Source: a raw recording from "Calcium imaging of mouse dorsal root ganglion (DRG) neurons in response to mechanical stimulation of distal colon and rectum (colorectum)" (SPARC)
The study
The authors record sensory neurons in DRGs (T12 to S1) still connected to the colorectum ex vivo, to find which respond to mechanical and chemical stimuli there and where they lie. VGLUT2 sensory neurons express the calcium sensor GCaMP6f (brighter when calcium rises).

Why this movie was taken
It is one of many routine recordings, not chosen for what it shows. It is the L5 ganglion of mouse 20200826, zymosan group (treatment details not given). The stimulus, read from the file name, is probably graded colorectal distension (15 to 60 mmHg); onset times are not recorded. Left: widefield GCaMP6f fluorescence, reduced in size. Right: the same field, aligned, showing each spot's rise over baseline relative to its surroundings (black none, white 6%), lightly smoothed in space and time; it hides changes shared by the whole field, and focus shifts, movement or debris can light it up. Rings or crescents there during tissue shifts are probably dust on the optics. 175 frames, one kept in 7 of 1225, so brief events can be missed. No time stamps (complete recordings in this series last about 30 to 35 s); scale unknown. Only a small share of a ganglion's neurons serve the colon.

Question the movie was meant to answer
Do any neurons in this ganglion change fluorescence during the recording, and if so which, when and for how long?

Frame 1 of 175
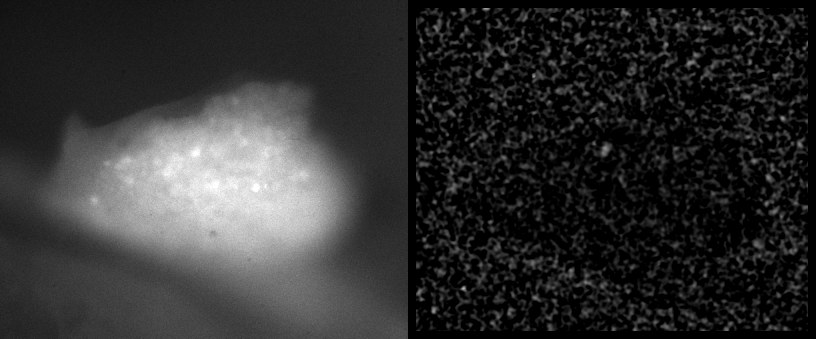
The L5 ganglion holds the cell bodies of sensory neurons, each with one axon that splits into a branch to the periphery and another to the spinal cord. When stretch opens mechanically gated channels in a colorectal ending, spikes travel along the axon and can invade the soma, where voltage-gated calcium channels open. GCaMP6f then brightens within a fraction of a second and fades over about a second or more as calcium is cleared, so repeated firing gives a larger, longer signal. The probable distension steps ask which neurons are wired to the colon and at what pressure they fire; zymosan, an inflammatory agent, can sensitise such afferents in other work. Few responders are expected, because most L5 afferents serve the hindlimb and other tissues.

At present the ganglion looks largely quiet. A few dozen somata stand out from a diffuse glow of deeper, out-of-focus neurons, but this standing brightness mixes sensor expression, depth and resting calcium, so it does not show firing. Only one bright soma, in the upper middle of the ganglion, coincides with a faint patch above baseline. It may be spontaneously active or recovering from earlier firing, though a slight shift of so bright a cell could look the same.

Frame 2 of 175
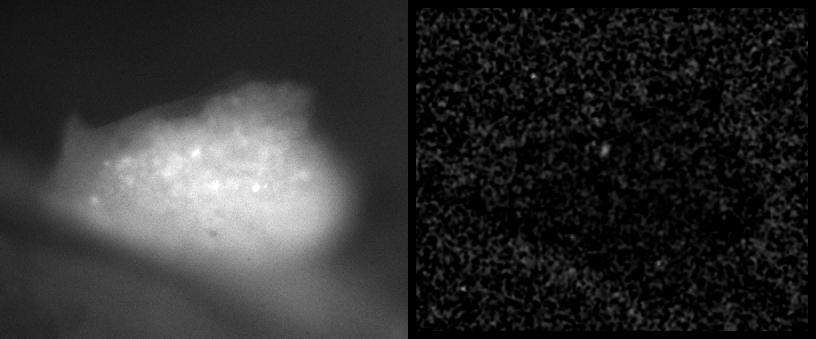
The ganglion stays quiet: no additional soma rises above the background flicker, so there is no sign yet of a colorectal afferent being recruited. The bright soma in the upper middle keeps its faint elevation at about the same strength. If kept frames are roughly 0.2 s apart, as the usual recording length suggests, that persistence fits calcium still being cleared after earlier spikes or low ongoing firing, because GCaMP6f fades more slowly than this interval. It does not settle the matter, since temporal smoothing links neighbouring frames and a small lasting displacement of the cell would also persist. A steady fall over the next second or so would favour recovery from firing. The sharp speck above the ganglion lies outside the tissue, so it cannot be a neuron responding.

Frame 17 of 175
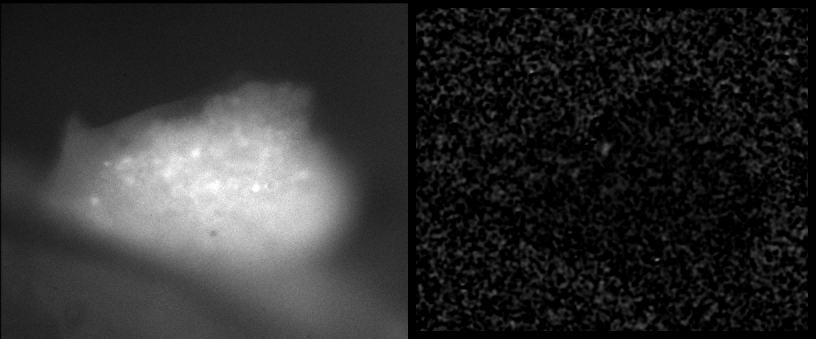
The ganglion is pulled a short way toward its upper edge early in this interval, yet no further soma is recruited. The pull begins at frame 8, reaches about 1% of the ganglion's length within four or five kept frames, under a second if the usual recording length holds, and is still held at frame 17. A distending colorectum tugging on the attached nerve could do this, but one shift alone does not show that distension has begun. No soma rises with it, so any colorectal afferents here are either unstimulated, below threshold or firing too little to register.

The bright upper-middle soma keeps its weak elevation, which wavers without a steady fall. That weakens the idea of recovery from a brief burst, because GCaMP6f should largely have faded by now. Low ongoing firing or slow calcium clearance could hold it up. Displacement explains it less well, because the elevation does not jump when the ganglion moves. A distinct rise and decay across the whole soma would be better evidence of firing.

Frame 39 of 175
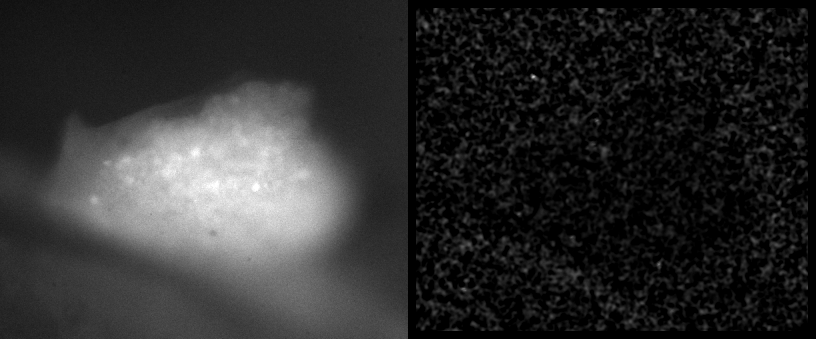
The ganglion is let go while its one candidate neuron slowly dims, and no other soma is recruited. The displacement that began at frame 8 holds until about frame 31, and the tissue is back at its starting position by frame 34, where it stays. That hold lasted roughly 4 to 5 s if the usual recording length holds. So clean a hold and release fits traction from a distension step that was applied and removed, although pressure was not recorded.

The bright upper-middle soma dims by about half a percent relative to its neighbours across this interval, and its patch weakens without vanishing. It fades smoothly and does not step when the ganglion returns, so displacement is an unlikely cause. Ongoing firing that wanes, slow clearance of an earlier calcium load, or faster bleaching of this bright cell could each produce it. A fade this slow is hard to explain by GCaMP6f decay after a short burst.

The rest of the ganglion shows no sign of colorectal input strong enough to detect.

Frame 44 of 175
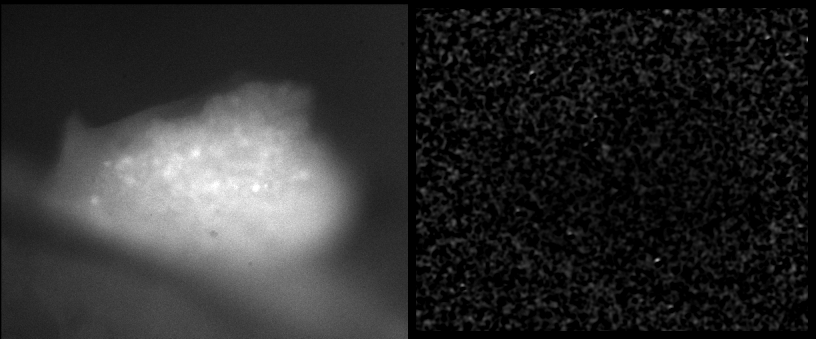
The ganglion is pulled again, toward its upper edge as before and about a third farther, and still no soma shows a clear rise and decay. The move takes place over frames 40 to 41 and then holds, about 1.5% of the ganglion's length from rest. It starts some 6 s after the first pull if the usual recording length holds. A second, larger and equally abrupt tug is what the next pressure of a graded distension would be expected to give through the attached nerve. Slow tissue relaxation does not fit so fast a move.

The upper-middle soma stays weakly elevated and unchanged by the pull. A very faint, soma-sized patch appears in the upper right of the ganglion in the last two frames, but it is too weak to call firing; a continued rise confined to one soma would change that.

The sharp points that brighten with the move, including the strongest near the ganglion's lower border, coincide with fixed dust or lie outside the tissue, so they are not neurons.

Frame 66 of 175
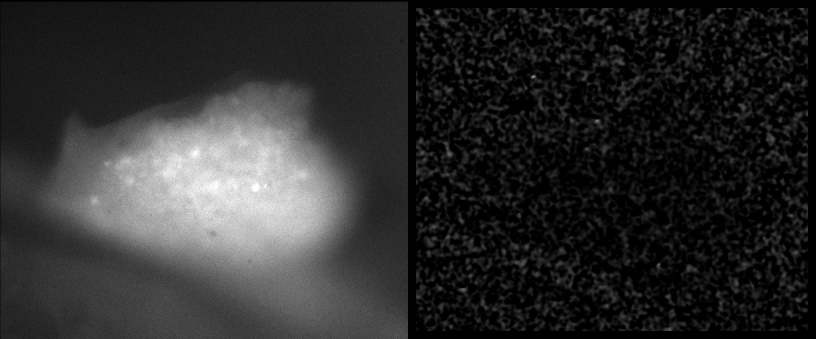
The ganglion is held under the second pull for most of this interval and then released, with no soma rising and decaying as a recruited colorectal afferent should. The displacement creeps slightly farther while held, as soft tissue under steady tension does. It drops back at frame 65, about 24 kept frames after it began, so this hold lasted as long as the first, roughly 4 to 5 s if the usual recording length holds. Two holds of equal length and growing size point to a programmed stimulus, probably distension, rather than bath flow or drift.

The upper-middle soma keeps dimming slowly, with no jump at the release. The faint upper-right patch did not grow into a response. Near the central cluster of bright somata, a weak, roughly soma-sized patch appears briefly midway and is then lost. A few spikes could do this, but it is no stronger than the flicker, so I would not count it.

If this was distension, any colorectal afferents in focus stayed below threshold or fired too little to detect.

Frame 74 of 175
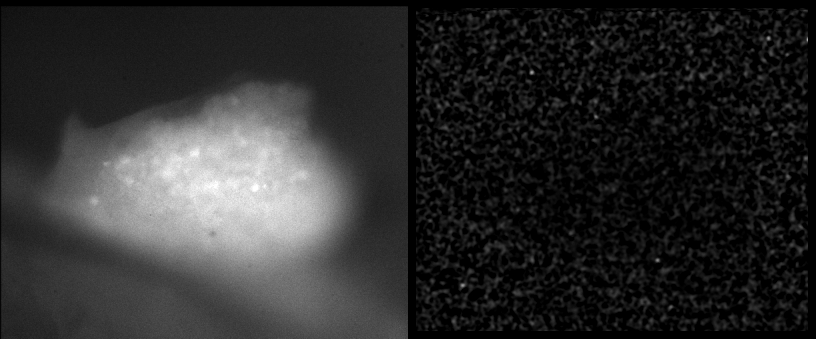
The ganglion relaxes back to rest and is then pulled a third time, farther than before, without any soma giving a clear rise and decay. The return from the second pull is slower than the first: a small residual displacement takes until about frame 70 to disappear, as expected of viscoelastic tissue. The next pull comes at frames 73 to 74 and carries the ganglion about 2% of its length from rest. The three pulls are evenly spaced and increase in size. In other work on this preparation, distension is given as rising steps of 15, 30, 45 and 60 mmHg, 5 s each (PMC6513768), so these are probably the first three steps.

Within the central cluster of bright somata, a very faint, roughly soma-sized patch shows around frames 69 to 71 and is gone by frame 73. The earlier weak patch was at the same place, so one neuron firing a few spikes is possible, but the change is under half a percent. It comes as the tissue settles and a faint band strengthens along the lower margin, so movement or focus probably contributes.

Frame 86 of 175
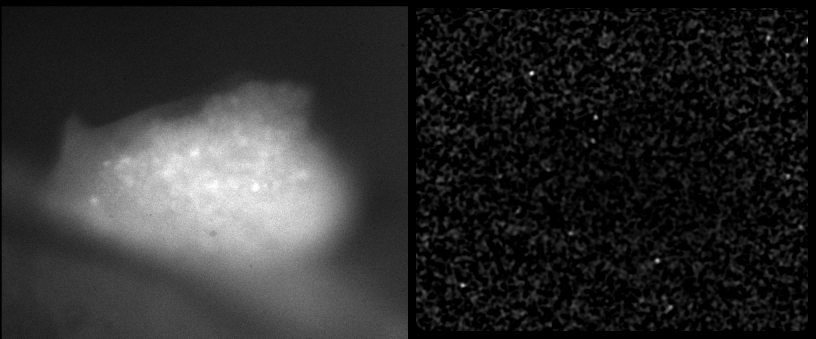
The ganglion is held under the third and largest pull so far, and its somata stay at rest for these roughly 2 s, if the usual recording length holds. None shows the rise and decay expected of a recruited colorectal afferent. If the pull marks a distension step near 45 mmHg, even afferents with high thresholds should be firing by now; in other work the few distension-sensitive L5 neurons responded only from 30 mmHg upward (PMC6513768). Silence here therefore suggests that such afferents are absent from the focal plane or fire very sparsely.

The weak patch in the central cluster does not recur, which weakens the idea of a neuron there firing now and then. The upper-middle soma continues its slow dimming.

Two of the sharp points lie within the ganglion's upper part, but they are smaller than a soma and rise in step with points outside the tissue, so they report displacement rather than calcium. Slow relaxation or drift would not produce a step this abrupt and then hold it.

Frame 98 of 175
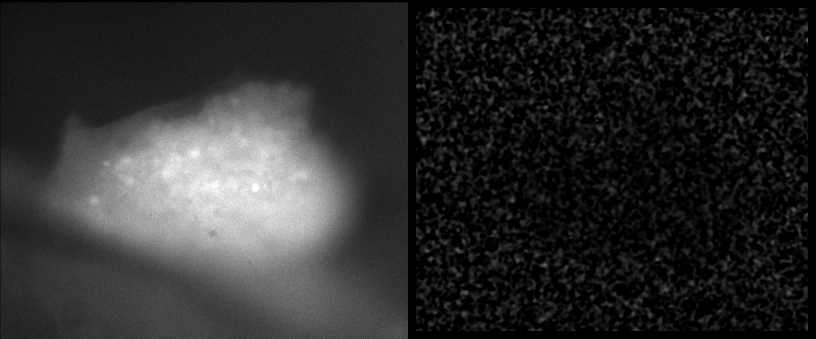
The third pull on the ganglion ends here, and no soma gives a clear calcium transient during or just after it. The displacement holds until frame 97 and drops at frame 98, about 24 kept frames after it began, which matches the two earlier holds. Unlike the first release, this one is incomplete at once: roughly a third of the displacement remains at frame 98, as stretched tissue recoils more slowly after a larger pull. The repeated, equal timing makes bath flow or a nudge to the stage unlikely and supports traction from distension steps.

The sharp points inside and outside the ganglion fade together with the release. Separate neurons would not be expected to clear calcium in such unison with spots beyond the tissue, so the two points in the ganglion's upper part are not firing cells.

Neither the upper-middle soma nor the central cluster shows renewed activity. If the third step was near 45 mmHg, it recruited no in-focus soma strongly enough to detect.

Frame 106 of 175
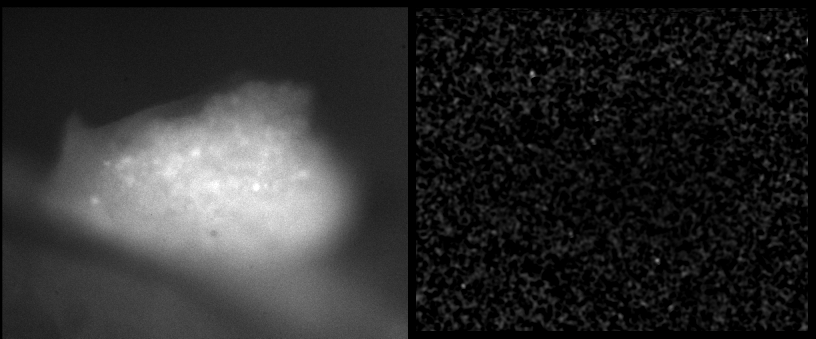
The ganglion recoils the last part of the way and is then pulled a fourth time, while its somata stay at rest. The displacement left from the third pull shrinks slowly through frame 104, a viscoelastic recovery that the smaller pulls needed less of. At frames 105 to 106 the tissue is drawn toward its upper edge again, already farther than in any earlier hold. This onset falls on the same rhythm as the other three, so it is probably the last and highest distension step rather than fluctuating bath flow or vibration.

No soma shows the soma-wide rise and slower decay expected when spikes from a colorectal ending invade the cell body, and the upper-middle soma and central cluster stay within the flicker. A high-threshold afferent that needed this pressure would only now begin to fire, so the next second matters. A tiny point near the ganglion's left end around frames 102 to 103 is smaller than a soma and gone by frame 105, so I would not count it as firing.

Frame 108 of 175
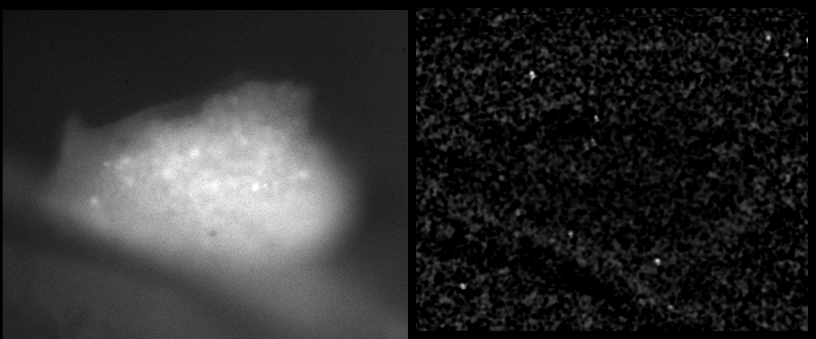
The ganglion reaches the full extent of the fourth pull, about 3.5% of its length, over half as far again as the third. The pull is nearly complete at frame 107 and holds at frame 108. A bright soma near the ganglion's right end may be starting to brighten, by about 1 to 2% over its level before the pull. Two kept frames, about 0.4 s if the usual recording length holds, cannot separate that from noise. The upper-middle soma stays within the flicker.

The dust-like points inside and outside the tissue strengthen together. A faint band brightens along the ganglion's lower margin while a strip just beyond it darkens, because the lower border does not follow the ganglion's body all the way and the tissue deforms slightly. Recruited afferents should light up as separate somata, so this paired change along the border reports movement, and it supports blaming movement for the similar band near frame 70.

So large a pull, arriving on the rhythm of the earlier three, fits the highest distension step. Tilt or a focus change can come with it and alter a soma's brightness.

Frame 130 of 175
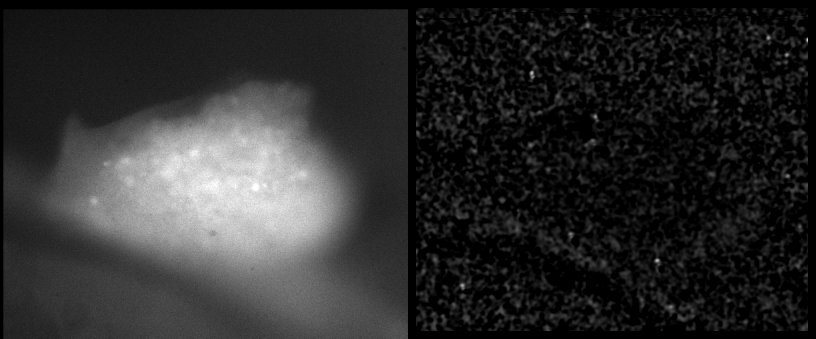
One neuron now gives a weak candidate response while the ganglion is held under its largest pull. A bright soma near the right end brightens by about 2% relative to its surroundings soon after the pull begins and stays up, with fluctuations, to about frame 130. The rise fills a soma-sized spot, and the same cell was about 1% brighter during the third hold. A high-threshold colorectal afferent driven by the highest distension step could do this; in other work all seven distension-sensitive L5 neurons were of that class (PMC6513768). A companion recording of this ganglion shows the same soma rising at the same stage.

Focus remains a serious alternative. Several other somata gain or lose up to about 1% in this hold, much the same ones in both recordings, and the rise is concentrated in the soma's centre, as sharper focus would make it. It is the largest change of any soma, but not proof of firing. The upper-middle soma and central cluster show no transient.

The band along the lower margin persists because the ganglion's body is drawn toward its upper edge and the border lags behind.

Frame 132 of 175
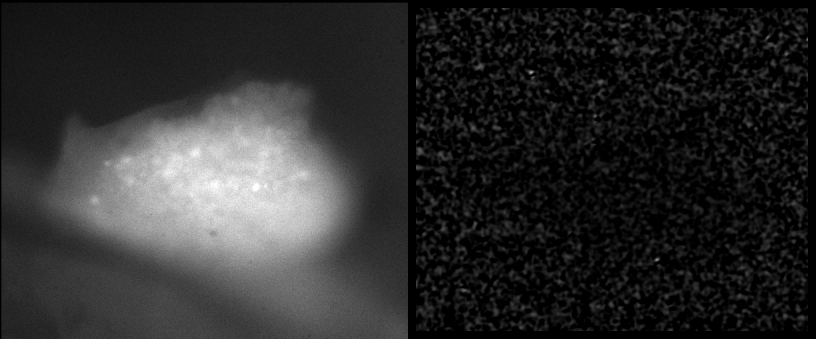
The fourth pull is released: the ganglion moves more than half of the way back by frame 131 and farther by frame 132. The release comes about 25 kept frames after the pull began, roughly 4 to 5 s if the usual recording length holds, as in the earlier three. This is probably the end of the highest distension step, although pressure itself was not recorded.

The soma near the right end dims with the release, losing about two thirds of its extra brightness within these two frames. That would suit firing that stops when the stretch ends, with GCaMP6f fading as calcium is cleared. A soma returning to its earlier focus would dim in the same way, so the coincidence does not separate the two. No other soma brightens, including the upper-middle soma and the central cluster, so the release itself drives no detectable burst.

The band along the lower margin and the dark strip beyond it are mostly gone by frame 131, while the dust-like points weaken together and only a few remain faint, which supports reading the band as displacement.

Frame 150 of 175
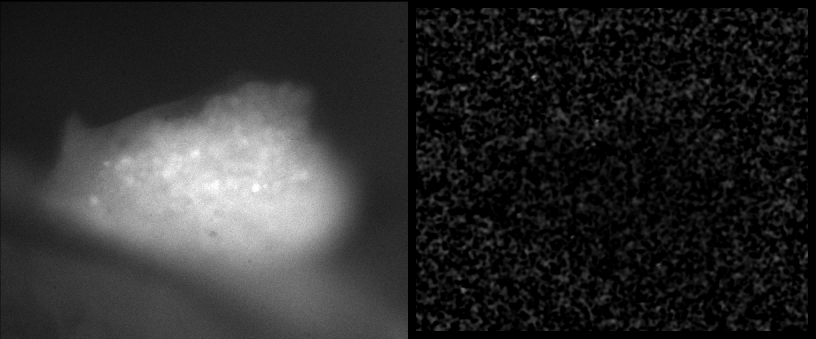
The ganglion recoils slowly from its largest pull, and no soma starts a calcium rise over these roughly 3.5 s, if the usual recording length holds. The remaining displacement shrinks from just over 1% of the ganglion's length to about half that by frame 139, then stays nearly constant. Stretched connective tissue creeps back in this way, and it recovers less completely than after the smaller pulls.

The candidate soma near the right end loses the rest of its extra brightness by about frame 135, within roughly a second of the release. Calcium clearance after firing would take about this long, but so would the tissue's return to its earlier focus. The upper-middle soma and the central cluster remain within the flicker, and no rebound firing is visible.

The dust-like points are nearly gone by frame 135, then return weakly and unevenly from about frame 138 onward. From about frame 147, a very faint, diffuse lightening lies just inside the ganglion's upper edge. It has no soma-sized outline and barely exceeds the flicker, so residual movement is a likelier cause than calcium entering a group of afferents.

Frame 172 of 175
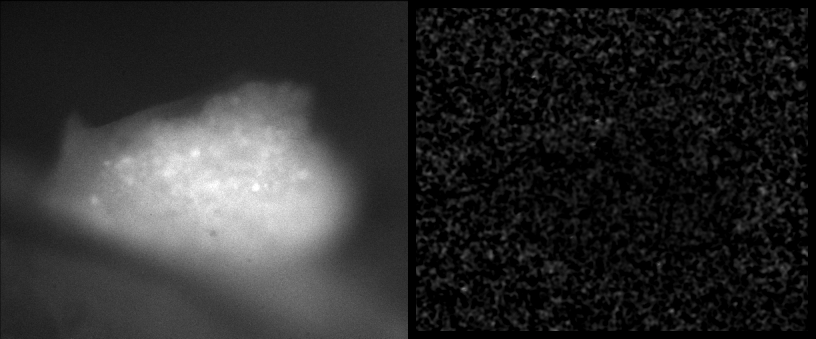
The ganglion's somata stay at rest over these last 4 s or so, if the usual recording length holds, and no fifth pull arrives. The tissue keeps a small, steady residual displacement, so it has not fully recovered from the fourth pull. The candidate soma near the right end does not brighten again; it drifts slightly dimmer instead. That is consistent with a cell that was active only during strong stretch, but equally with one brought into better focus by it.

The upper-middle soma stays at the level it reached during the fourth pull. Its early elevation was the start of a slow fade of nearly 2% relative to its neighbours, which ran through all the pulls and releases without following them. Bleaching probably explains much of that, since a companion recording of the ganglion shows a similar net fade in this cell.

The faint lightening inside the upper edge comes and goes without gathering into somata, and a similar haze appears at the right margin around frames 154 and 172. Both follow tissue borders, so slight movement remains likelier than firing. One weak candidate says nothing firm about zymosan sensitisation.

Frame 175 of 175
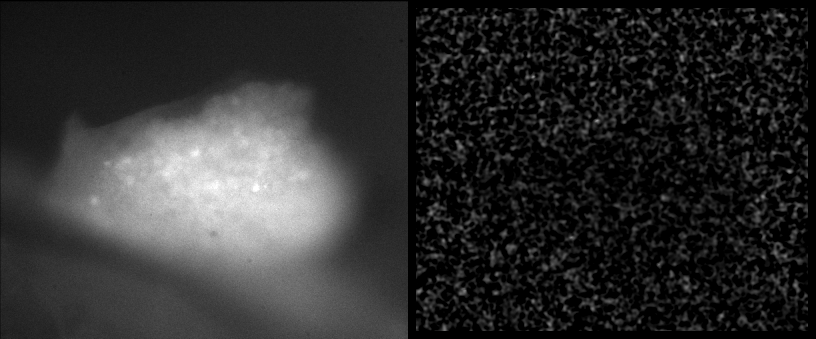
The ganglion ends the recording at rest: no soma shows a calcium rise and decay over these last three kept frames, about 0.5 s if the usual recording length holds. The upper-middle soma and the candidate near the right end both stay within the flicker.

A faint haze just inside the upper edge gathers slightly beside a dust-like point in frames 173 and 174, then is lost in frame 175. Weak firing in a deeper, blurred neuron could look like this, but the haze barely exceeds the flicker and lies where earlier shifts changed the signal, so slight movement is likelier. The coarser flicker in frame 175 spans tissue and bath alike, so it is noise rather than neurons becoming active.

The answer is therefore no convincing responder. The soma near the right end, about 2% brighter during the fourth and largest pull, is the best candidate, with focus change as its main rival. If the four pulls were distension steps, as their rhythm and rising size suggest, this plane of the L5 ganglion holds at most one weakly driven afferent that could be detected.

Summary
VGLUT2 sensory neurons in this L5 ganglion send axons to peripheral targets, a few probably to the colorectum. When an ending is stretched enough, spikes can invade the soma, open voltage-gated calcium channels and brighten GCaMP6f within a fraction of a second. Clearance then dims it more slowly.

The ganglion was pulled toward its upper edge four times, each time farther: about 1%, 1.5%, 2% and 3.5% of its length. The holds ran over frames 8 to 31, 41 to 64, 74 to 97 and 106 to 130, each about 4 to 5 s if the recording lasted 30 to 35 s. They began at even intervals, and recoil became slower and less complete. This matches a distension protocol of 15, 30, 45 and 60 mmHg in 5-s steps used on this preparation (PMC6513768), so the colorectum was probably pulling on the nerve. A companion recording of this ganglion moved with the same timing.

Almost no soma followed. One bright soma near the right end rose about 2% during the fourth pull and about 1% during the third. The bright upper-middle soma only faded slowly, by nearly 2%, until about frame 115.

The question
No neuron changes fluorescence convincingly as a response. The best candidate is the soma near the right end: up from about frame 106 to 130 (18 to 26 s), back by about frame 135, and repeated in the companion recording. Focus could explain it, since other somata changed by up to about 1% in the same hold and its rise was concentrated in its centre. The upper-middle soma's fade ignored the pulls and is probably largely bleaching. Sharp points and border bands, as in frames 44 and 130, follow the tissue's movement.

The movie answers the question partly. It argues against strong, sustained activity in well-focused somata. Changes much below 2 to 3%, deep neurons and brief transients could be missed. Pressure was not recorded, and one weak candidate cannot show whether zymosan sensitised anything.

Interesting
1. The right-end soma brightened most under the strongest pull. In other work only 0.9% of colorectal afferents lay in L5, and all seven responded only to noxious distension (PMC6513768), so a high-threshold afferent is plausible. Confidence is low. Recording at full frame rate through several focal planes, with a calcium-insensitive reference protein, would separate calcium from focus.

2. The ganglion's position may itself record the stimulus. The four-step movement is nearly certain; its link to pressure is probable. Logging pressure alongside displacement, then pulling the nerve without distending the colon, would test this and show whether traction alone excites somata.

3. Recoil slowed after larger pulls, and the tissue did not fully return after the fourth. This suggests viscoelastic creep in the nerve or ganglion capsule, which is a guess. Repeating the steps in random order would show whether size or history matters.

